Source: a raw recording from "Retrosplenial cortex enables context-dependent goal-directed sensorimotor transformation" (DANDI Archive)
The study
The authors ask how context changes the flow of cortical activity from sensation to movement. Thirsty head-fixed mice learn to lick for water within 1 s of a 3 ms deflection of one whisker, but only during one of two background noises, which alternate every 20 trials. Licking after a 10 ms tone is always rewarded.

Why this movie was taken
It is one of many routine recordings, not chosen for its content. Awake mouse PB178; left dorsal cortex through the cleared skull, widefield; single cells are not resolved. jRGECO1a (mouse line inferred) brightens with population calcium; blood volume also alters brightness. One dF/F panel, each pixel's 25th percentile subtracted; black -4.6%, white +14.5%. No haemodynamic, motion or bleaching correction. Anterior right, lateral up, midline at the bottom; the top right corner is outside the brain. Stated pixel size 27.8 µm. 200 frames, 0.15 s each (15 raw frames averaged), 0-29.85 s. Brown noise (whisker rewarded). Whisker deflections at 2.9 and 13.3 s, no-stimulus trial at 21.0 s; no lick response in any; other movements not listed. Approximate positions (% from left, top): whisker S1 (36,42), whisker S2 (34,26), tongue/jaw M1 (74,52), whisker M1/M2 (70,81), retrosplenial (43,90).

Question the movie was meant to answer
Where and when does cortical fluorescence change, if at all, around whisker deflections and at other times?

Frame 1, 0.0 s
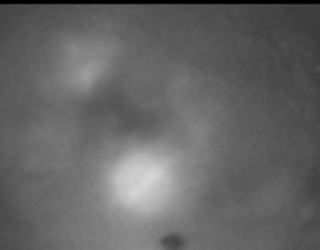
The left dorsal cortex of an awake mouse works here as a set of linked maps. Thalamic input carrying a whisker deflection normally reaches whisker S1 first, then S2 and whisker motor cortex follow within tens of milliseconds. When the animal acts on the touch, activity typically extends to tongue/jaw motor cortex, which helps drive licking. jRGECO1a reports pooled calcium in many neurons and their processes. Each frame averages 150 ms, so much of that fast sequence will merge, and slower blood-volume changes will mix in. Brown noise makes whisker touch rewarded in this block, so the test is how far a touch signal spreads in trials where the mouse does not lick.

At 0 s, 2.9 s before the first deflection, the cortex is already unevenly active. A compact medial territory, anteromedial to whisker S1 and lateral to retrosplenial cortex, sits roughly 10% above its own low baseline. Its location suggests hindlimb/trunk S1, so limb or postural movement could be driving it, though no movement record confirms this. A weaker patch lies posterior to S2, perhaps in or near auditory cortex. Whisker S1 is comparatively quiet, and neither tongue/jaw nor whisker motor cortex stands out. One frame cannot tell whether the medial activity is rising or fading.

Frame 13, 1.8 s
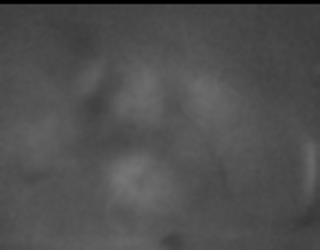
The cortex passes through a spontaneous bout of activity and settles toward its low baseline before any whisker is touched. The medial territory, probably hindlimb/trunk S1, is already near its maximum at 0 s: it holds at about 11%, crests near 0.6 s at roughly 12-13%, and activity extends anterolaterally, probably into forelimb sensorimotor cortex. That pairing would fit a limb or postural movement, though none is documented. It then falls to about 3-4% by 1.8 s.

The patch posterior to S2 holds until 0.9 s, then largely collapses by 1.2 s, as a more posteromedial area, possibly visual cortex, brightens briefly. This staggered order argues against one brain-wide brightness change. Vessel-shaped lines, including a curved one along the anterior and medial margin, point to added vascular or motion signal.

By 1.8 s, weak activity appears just anterior to the whisker S1 centre and farther anteriorly, perhaps in face or forelimb cortex. It precedes the deflection by 1.1 s, so touch did not evoke it.

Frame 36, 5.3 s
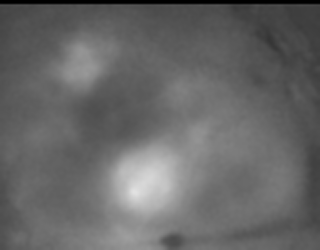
Whisker S1 probably registers the touch, in a cortex that had already fallen quiet. After a brief burst just anterior to whisker S1 at 2.55 s, frontal and sensorimotor cortex drops by 2.7 s, before the deflection, and tongue/jaw S1 sits at the scale floor (-4.6% or lower) from 2.85 to 3.0 s. Within that trough, a small focus about 0.3 mm from the whisker S1 centre stands 1.7% above its surroundings at 3.0 and 3.15 s, then fades by 3.6 s. Nothing comparable appears there in the preceding 2.9 s. Its position, size and timing fit a barrel-column response.

No matching focus appears in S2 or whisker motor cortex. At 3.15 s frontal and medial cortex, including whisker M1/M2, rises broadly by about 3%; this could be rebound or movement as easily as spread of touch. Suppression then shifts backward: anterior cortex recovers by 3.6 s while visual and retrosplenial areas dip, as in a travelling down-state, though uncorrected blood volume may contribute.

From 4.7 s the medial territory and the patch posterior to S2 rise together, reaching about 12% and 7% at 5.3 s, while whisker S1 lags. Starting 1.8 s after touch and repeating the opening pairing, this is probably movement- or state-related.

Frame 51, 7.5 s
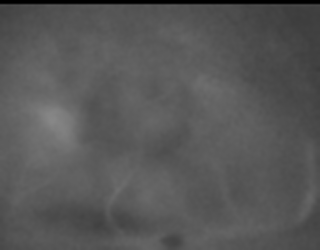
The cortex runs through a second, broader wave of activity and then quiets, 3-4.6 s after the touch and without whisker S1 leading it. The medial territory (probably hindlimb/trunk S1) falls from about 12% to 7% by 5.7 s as activity strengthens anterior to whisker S1, reaching about 6% at tongue/jaw S1 and 5% at tongue/jaw M1. It then reignites to about 11% at 6.3 s together with visual and retrosplenial cortex, while frontal areas fade. Whisker S1 stays a comparatively dim island, which argues against both a delayed touch response and a uniform brightness artefact. An arousal fluctuation or movement sequence could recruit these areas, but neither is recorded.

Most of this wave collapses between 6.8 and 7.2 s. By 7.5 s only a lateral visual patch remains at about 5%, and posteromedial cortex near retrosplenial has fallen to around 0-1%. Vessels crossing the medial territory and along the anterior margin emerge from about 6 s and outlast the calcium-like signal, so a delayed blood-flow or oxygenation response, or slight motion, probably contributes to the late decline.

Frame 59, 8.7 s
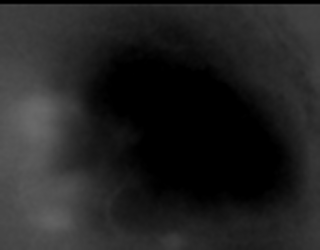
Frontal and sensorimotor cortex falls into a second, deeper trough 5-6 s after the touch, with no listed stimulus to explain it. Dimming emerges in anterior cortex by 8.0 s and extends back toward whisker S1 by 8.2 s. By 8.6 s the anterior part has partly recovered while the deficit sits farther back, again suggesting a travelling drop in population firing.

Then, between 8.6 and 8.7 s, a broad territory from anterior S1 to frontal cortex falls to the scale floor (-4.6% or lower), hiding its true depth. This is too abrupt for blood volume alone. Synchronous withdrawal of activity is plausible, but motion or optical change remains possible. Lateral visual cortex stays near 2-3%, so the loss is regional.

Near 8.2-8.4 s, a small focus briefly outlasts its surroundings. It lies about 1 mm anterior to the site that lit after the touch at 3.0 s, probably in anterior snout or face S1. The touch site itself stays dim, so this spontaneous focus does not repeat the touch response; it shows instead that neighbouring parts of the body map can stay active while the cortex around them falls quiet.

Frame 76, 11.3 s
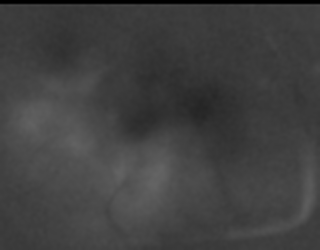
The cortex rebounds from its deep trough in a front-to-back sequence, then orofacial cortex fires in brief repeated bursts, all with no listed stimulus. Frontal cortex recovers to around 0% by 9.2 s, while whisker S1 and visual cortex are now depressed. At 9.6 s a band along tongue/jaw S1 and M1 reaches about 5%. Activity then shifts back toward S2 and the anterior edge of whisker S1 by 9.9 s, and weakly onto whisker S1 by 10.4 s, while visual cortex stays low.

This staggered recovery favours a travelling down-state followed by rebound firing over one global optical artefact, though motion at the abrupt onset remains possible. The band fires again at 10.5 s (about 4%), dims to about -2% at 10.8 s, jumps to about 4% at 10.95 s and falls once more. Such half-second alternation suits synchronized spiking; orofacial movement could accompany it, so it need not indicate a decision to lick.

By 11.3 s the medial territory and visual cortex rise to about 2-3%, much weaker than their earlier bouts. A vessel along the anteromedial margin stays bright from 9.2 s while cortical patterns change around it, suggesting a slower vascular or displacement signal.

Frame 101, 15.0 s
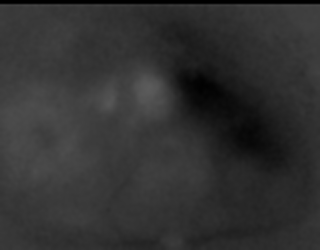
Whisker S1 probably answers the second touch with a brief focal response, while orofacial cortex alternates around it between firing and probable silence. The band along tongue/jaw S1 and M1 rises to about 5% at 11.8 s; cortex just anterior to whisker S1 flares to 6% at 12.3 s; the band then reaches the scale floor by 12.4 s, rebounds to about 4% at 12.9 s, and is back at the floor at 13.2 s, just before the touch.

At 13.35 s, within about 0.15 s of the deflection, a focus appears at the same place beside the whisker S1 centre as after the first touch. It stands 1.7% above its surroundings, halves by 13.5 s and is gone by 13.65 s. No other time so far shows such contrast there, so the repeat makes a barrel-column response likely. No distinct focus follows in S2 or whisker motor cortex.

The tongue/jaw band leaves the floor in the same frame and swells to about 6% at 14.1-14.25 s. It rebounded just as abruptly at 12.75 s without touch, so this cannot be assigned to touch. By 15.0 s the band falls to about -4%, leaving foci near and just anterior to whisker S1. The anteromedial vessel turns from bright to dark by 14.4 s, indicating slower vascular change or displacement.

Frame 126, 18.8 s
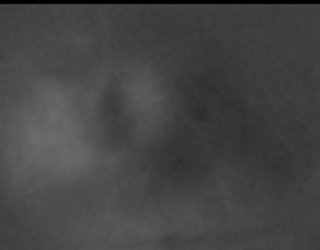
Orofacial cortex goes through further cycles of probable silence and firing, ending in a strong burst before activity shifts to visual cortex, all with no listed stimulus. The tongue/jaw band partly recovers by 15.6 s while a focus just anterior to the whisker S1 centre reaches about 3%. The band is at the scale floor at 16.2-16.35 s, with weak activity nearer whisker S1, then rebounds along an arc at 16.5 s.

By 16.8 s the band is low again; the trough extends back toward whisker S1 but spares the medial territory along a fairly sharp edge, and retrosplenial cortex dips too. Losses that appear to follow map borders favour withdrawn firing over a general optical change, perhaps through reduced shared thalamic or recurrent drive.

After a mild recovery at 17.6 s, tongue/jaw S1 bursts to about 7% at 17.85 s with M1 near 4%, and collapses within one frame. A focus just anterior to whisker S1 reaches 5% at 18.3 s and activity returns to the band at 18.6 s. Visual cortex meanwhile rises to 3-4% from 18.0 s and holds through 18.8 s while a strip through whisker S1 dims, possibly reflecting a change in arousal. The dark anteromedial vessel fades by 18.1 s as fine vessels brighten, so vascular change or motion also contributes.

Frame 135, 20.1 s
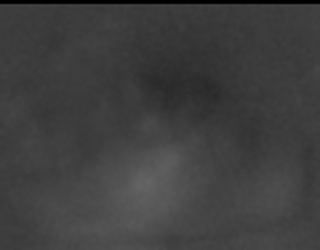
The anterolateral band, centred on tongue/jaw S1 and extending through tongue/jaw M1, fires its strongest burst so far, more than a second before the no-stimulus trial. It first sinks to about -2% at 18.9 s while the visual bout fades. By 19.2 s it rebounds to about 5% along its length, as a small patch posterior to S2 lights briefly. Tongue/jaw S1 peaks near 8% at 19.5 s with M1 near 5%, and activity spreads back toward S2 and the anterior edge of whisker S1 by 19.6 s. The probable forelimb cortex medial to the band reaches only about 2.5%, so this is mainly an orofacial event.

The burst shrinks at 19.8 s and is gone at 20.1 s, when the band is again slightly below baseline and the medial territory rises to about 2-3%. Rise and collapse within a second suit synchronized spiking better than blood volume. A jaw or tongue movement could drive it, as could rebound after silence. Because no touch preceded it closely, strong tongue/jaw activity alone cannot identify a touch-guided lick command.

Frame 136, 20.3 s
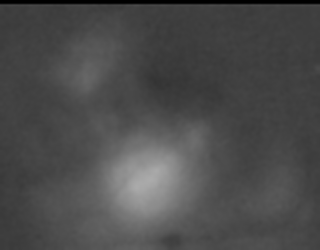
The medial territory, probably hindlimb/trunk S1, ignites abruptly, climbing from 2-3% to about 8% within one 0.15 s frame, 0.7 s before the no-stimulus trial. The patch posterior to S2 rises with it, from near 0% to about 3%, and a small focus anterolateral to the medial territory, perhaps in forelimb S1, also appears. Whisker S1 stays near 1%, and the anterolateral band that had just burst remains near baseline.

This is the third pairing of the medial territory with the posterior patch, after 0 s and 4.7-5.3 s. Because it recurs with no touch nearby, the rise that followed the first deflection is unlikely to have been touch-evoked. Separate sites brightening together this fast fit shared drive to neurons better than blood volume. A limb or postural movement could supply it, with the posterior patch being auditory cortex or a body region of S2, but no movement record tests this.

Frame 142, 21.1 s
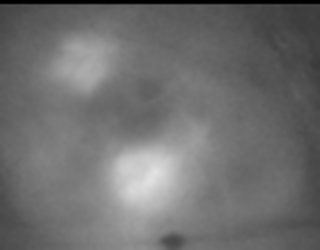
The cortex builds from a two-site burst into a broad rise, and most of it comes before the no-stimulus trial opens at 21.0 s. The medial territory, probably hindlimb/trunk S1, keeps climbing from 8% to about 12%, with a sharper, map-like edge. The patch posterior to S2 changes little until 20.7 s, then climbs to about 7-8% by 21.1 s. Meanwhile visual, frontal and sensorimotor cortex lift together from near 0% to about 3-4%. Whisker S1 and cortex just anterior to it rise too, but stay a dim island near 2-3%.

This repeats the 4.7-5.3 s pattern closely, so that rise needed no touch. Local firing followed by a general lift would fit a body movement with rising arousal; in other mice, movement raises activity across dorsal cortex. The broad component, shared by so many areas, could also include motion or vascular signal, but the sharply bounded sites favour neuronal activity.

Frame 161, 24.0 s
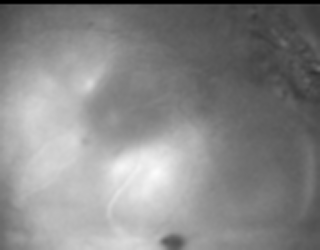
The medial territory, probably hindlimb/trunk S1, now stays active for over 3 s, outlasting its earlier bouts, and visual cortex joins it. The medial signal dips to about 9% at 21.6 s as a visual focus reaches about 7%, then recovers to 12-13% by 22.1-22.5 s. At 23.1 s it extends anterolaterally, probably into forelimb S1, while the visual focus fades through 23.6 s. Tongue/jaw M1 stays low after the no-stimulus trial opens, in line with no licking.

Between 23.6 and 24.0 s, visual cortex jumps to about 10% and the medial territory to 13-14%. Whisker S1 remains a sharply bordered island near 5%, and frontal cortex stays near 3%. Mottled texture appears simultaneously at the anterolateral edge, implying displacement, so the mouse probably moved. Motion may add signal, but the areal borders favour movement- or arousal-linked firing. Vessels emerge from 22.1-22.5 s, about 2 s after the medial onset, fitting a delayed vascular response.

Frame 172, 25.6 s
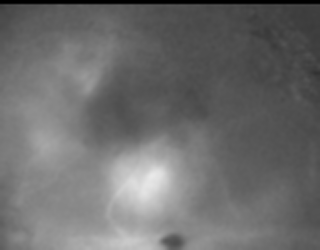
The medial territory, probably hindlimb/trunk S1, reaches its strongest activity so far and then holds on as surrounding cortex quiets. Its anterior core reaches the scale ceiling (14.5% or more) at 24.3-24.6 s, while the rest of the territory stays just below it. Activity extends anterolaterally, probably into forelimb S1 at about 10%, while visual cortex begins to fade from its 12% peak. A general lift tops out near 24.9 s, with whisker S1 at about 6% and whisker M1/M2 near 8%. This sequence suggests changing regional drive, perhaps continued limb or postural movement with arousal.

From 25.1 s the broad component drains quickly: whisker S1 falls from about 5-6% to 1-2% by 25.6 s and the forelimb extension retracts. The medial core stays near 12%, and the strip posterior to S2 near 6%, so their shared drive outlasts the general lift.

Vessel lines sharpen and fade within 0.3 s together with the anterolateral mottling, both weaker at 24.3 and 25.4 s. This points to displacement, so the delayed vascular response I proposed at 24.0 s is less secure.

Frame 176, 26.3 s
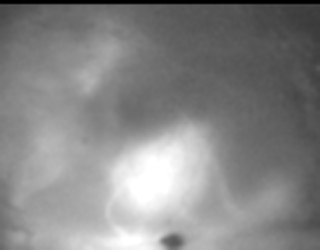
The medial territory, probably hindlimb/trunk S1, re-ignites rather than winding down, and this time draws in adjoining forelimb S1 and a separate frontal site. The anterolateral extension, only a faint strip at 25.8 s, fills in within one frame to about 8% at 25.9 s and reaches roughly 11-12% by 26.3 s, when the medial core is back at the scale ceiling. A patch in medial frontal cortex, anterior to the whisker M1/M2 centre, strengthens from 25.9 s to about 7%. Tongue/jaw M1 stays near 2-3%, so this is not the orofacial pattern of 19.5 s.

Sensory and premotor limb areas working together through a new phase of movement would fit, though no movement record confirms it. A broader lift follows: by 26.3 s visual and retrosplenial cortex brighten and whisker S1 rises from about 1% to 4%, perhaps with arousal. The marginal vessels fade at 25.9 s and return by 26.1 s, so displacement probably adds signal, but the local surge begins before the general lift.

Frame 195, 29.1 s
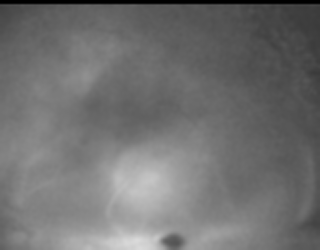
The medial territory, probably hindlimb/trunk S1, stays engaged almost 9 s after its 20.3 s ignition, and a second broad surge recruits the cortex around it. By 27.0 s its core falls from the scale ceiling to about 11%, and the forelimb extension drops by roughly half. Between 27.5 and 27.8 s visual cortex climbs from 8% to 12%, the core returns to about 14%, the forelimb extension to 11%, and whisker S1 to about 5.5%. Tongue/jaw M1 reaches only about 4.5%. The surge eases by 28.4 s, and a smaller one follows at 28.7 s, when the extension is back near 10% and the patch posterior to S2 broadens. Successive movement phases or repeated arousal could drive this, with neither recorded.

The midline strip beside retrosplenial cortex is at the scale ceiling through much of 26.4-28.2 s while vessels sharpen. Calcium-insensitive recordings from other mice show similar midline and vessel brightening, so sinus blood or displacement probably inflates the medial and retrosplenial values.

Between 28.7 and 29.1 s nearly all these areas weaken together: the core falls to about 9%, visual cortex to 6%, and the extension retracts. Withdrawal of shared drive could explain this, but vessels fade at the same time and the anterior margin turns bright, so displacement probably contributes.

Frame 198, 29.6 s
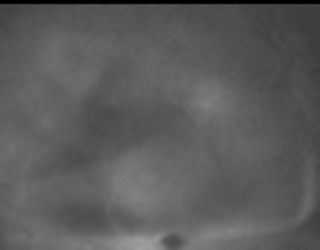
The medial territory, probably hindlimb/trunk S1, finally disengages about 9 s after it ignited: its core falls from about 9% to 5% within 0.5 s, fastest after 29.3 s. Posterior cortex withdraws too, in sequence. A dip beside lateral visual cortex at 29.3 s gives way by 29.4 s to troughs farther medially, in visual cortex and beside retrosplenial cortex, which drops from about 5% to 2%. This shifting, patchy loss looks like falling firing, perhaps as a movement or aroused state ends, rather than uniform dimming.

As these areas quiet, a compact site at tongue/jaw S1 climbs from about 3% to 5%. It is the centre of the orofacial band that cycled earlier, so the cortex may be returning to that rhythm; no listed touch drives it. The marginal vessel stays bright while the medial territory fades, so vascular or displacement signal does not explain the local decline.

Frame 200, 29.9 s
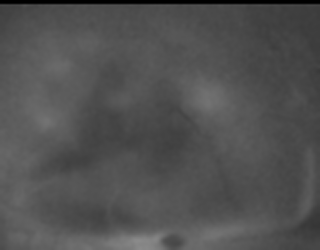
The medial territory, probably hindlimb/trunk S1, completes its disengagement as the movie ends. Its core falls from about 5% to 3% by 29.7 s and to about 2% by 29.9 s, losing its outline, while cortex just anterolateral to it sinks to near 0%. The cortex beside retrosplenial dips furthest at 29.7 s and then recovers slightly. The tongue/jaw S1 site weakens only to about 4%, and a small lateral visual focus persists, so shared drive is lost regionally. A faint spot at the whisker S1 centre, roughly 1% above its surroundings, mostly stays up as neighbours dim, with no touch listed. A dark vessel sharpens beside the tongue/jaw site, so vascular change or displacement may add to the decline.

Across the movie, the largest changes arose without a nearby deflection. Touch left a small local mark: both deflections were followed within about 0.25 s by a focus about 1.7% above its surroundings, at the same place beside the whisker S1 centre and of that contrast at no other time. No clear spread to tongue/jaw M1 can be tied to touch in these trials without licking, because that area rebounded just as abruptly at other times.

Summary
Dorsal cortex works as linked maps, each driven by sensory input, movement, arousal and its neighbours. Here internal or movement-related activity was far larger than the response to touch. The medial territory, probably hindlimb/trunk S1, was active with a patch posterior to S2 at 0-0.9 s, again at 4.7-6.9 s, and from 20.3 s. The last bout drew in visual and probable forelimb cortex, reached the scale ceiling at 24.3-24.6, 26.3 and, with the midline, 27.8-28.1 s, and ended by 29.9 s.

Between bouts, tongue/jaw S1 and M1 alternated between troughs, probably silences, and firing, often within half a second. Tongue/jaw S1 was at or near the scale floor at 2.9-3.0, 8.7-9.0, 12.4-12.6, 13.2 and 16.2-16.4 s, and the band burst at 9.6, 10.5, 10.95, 11.8, 12.9, 14.1-14.3, 17.85 and, most strongly, 19.5 s. Some troughs shifted backward across the cortex, as travelling down-states would. The abrupt, regional changes fit synchronized population firing, probably governed by arousal and movement, but neither was recorded. Uncorrected blood volume and displacement add to the signal, most at the midline and along vessels.

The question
The movie answers partly. Around touch, each deflection was followed within about 0.25 s (3.0-3.15 and 13.35 s) by a focus at the same site, about 0.3 mm from the whisker S1 centre, 1.7% above its surroundings and gone within 0.3-0.7 s. No other moment in the clip reached that contrast there, so a barrel-column response is likely. Both came while tongue/jaw cortex was in a trough that had begun before the touch.

No distinct focus followed in S2 or whisker motor cortex. Frontal cortex rebounded within 0.3 s of both touches, but did so just as abruptly at 9.15, 12.75 and 16.5 s without one, so no spread to tongue/jaw M1 can be tied to touch. In a delayed-licking whisker task, the touch-evoked sequence was also weaker when mice failed to lick (PMC8285666). At other times fluorescence changed across most of the cortex: the strongest rises (24.3-28.1 s) and the deep trough at 8.7 s had no deflection nearby, and the rise from 20.3 s began before the no-stimulus trial opened. Two deflections without licking cannot show how context or licking changes the response.

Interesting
1. Tongue/jaw troughs and bursts repeated through 8-20 s, outside the strong medial bouts. This suggests a switch between a quiet, synchronized state and an engaged one; awake rodents show large slow fluctuations when quiet (PMC6331430). Tongue/jaw S1 changed by up to 7% in one frame here, but by no more than about 1.5% in two calcium-insensitive recordings from other mice, so blood alone is unlikely. Confidence is moderate to good. Pupil, face video and local field potentials would test it, and sorting many deflections by cortical phase would show whether troughs weaken touch responses or merely make them visible.

2. The medial territory and posterior patch rose together three times. They may share limb or postural drive, or the patch may be auditory cortex. I am fairly sure of the pairing, but unsure of its cause. The calcium-insensitive recordings also brightened by up to 6% over medial and retrosplenial cortex, without a compact patch, so the late medial values are probably inflated. Limb tracking, sensory mapping and haemodynamic correction would settle this.

3. Whisker S1 stayed a dim island during broad activity (5.3-7.2 s and 20.3-29 s), rising to at most about 6-7% while neighbours reached 10-14%. It may receive less movement drive or be actively inhibited, but its baseline or local blood volume could also produce this. Confidence in the cause is low. Whisker tracking, interneuron imaging and a calcium-independent control in the same mouse would separate these.

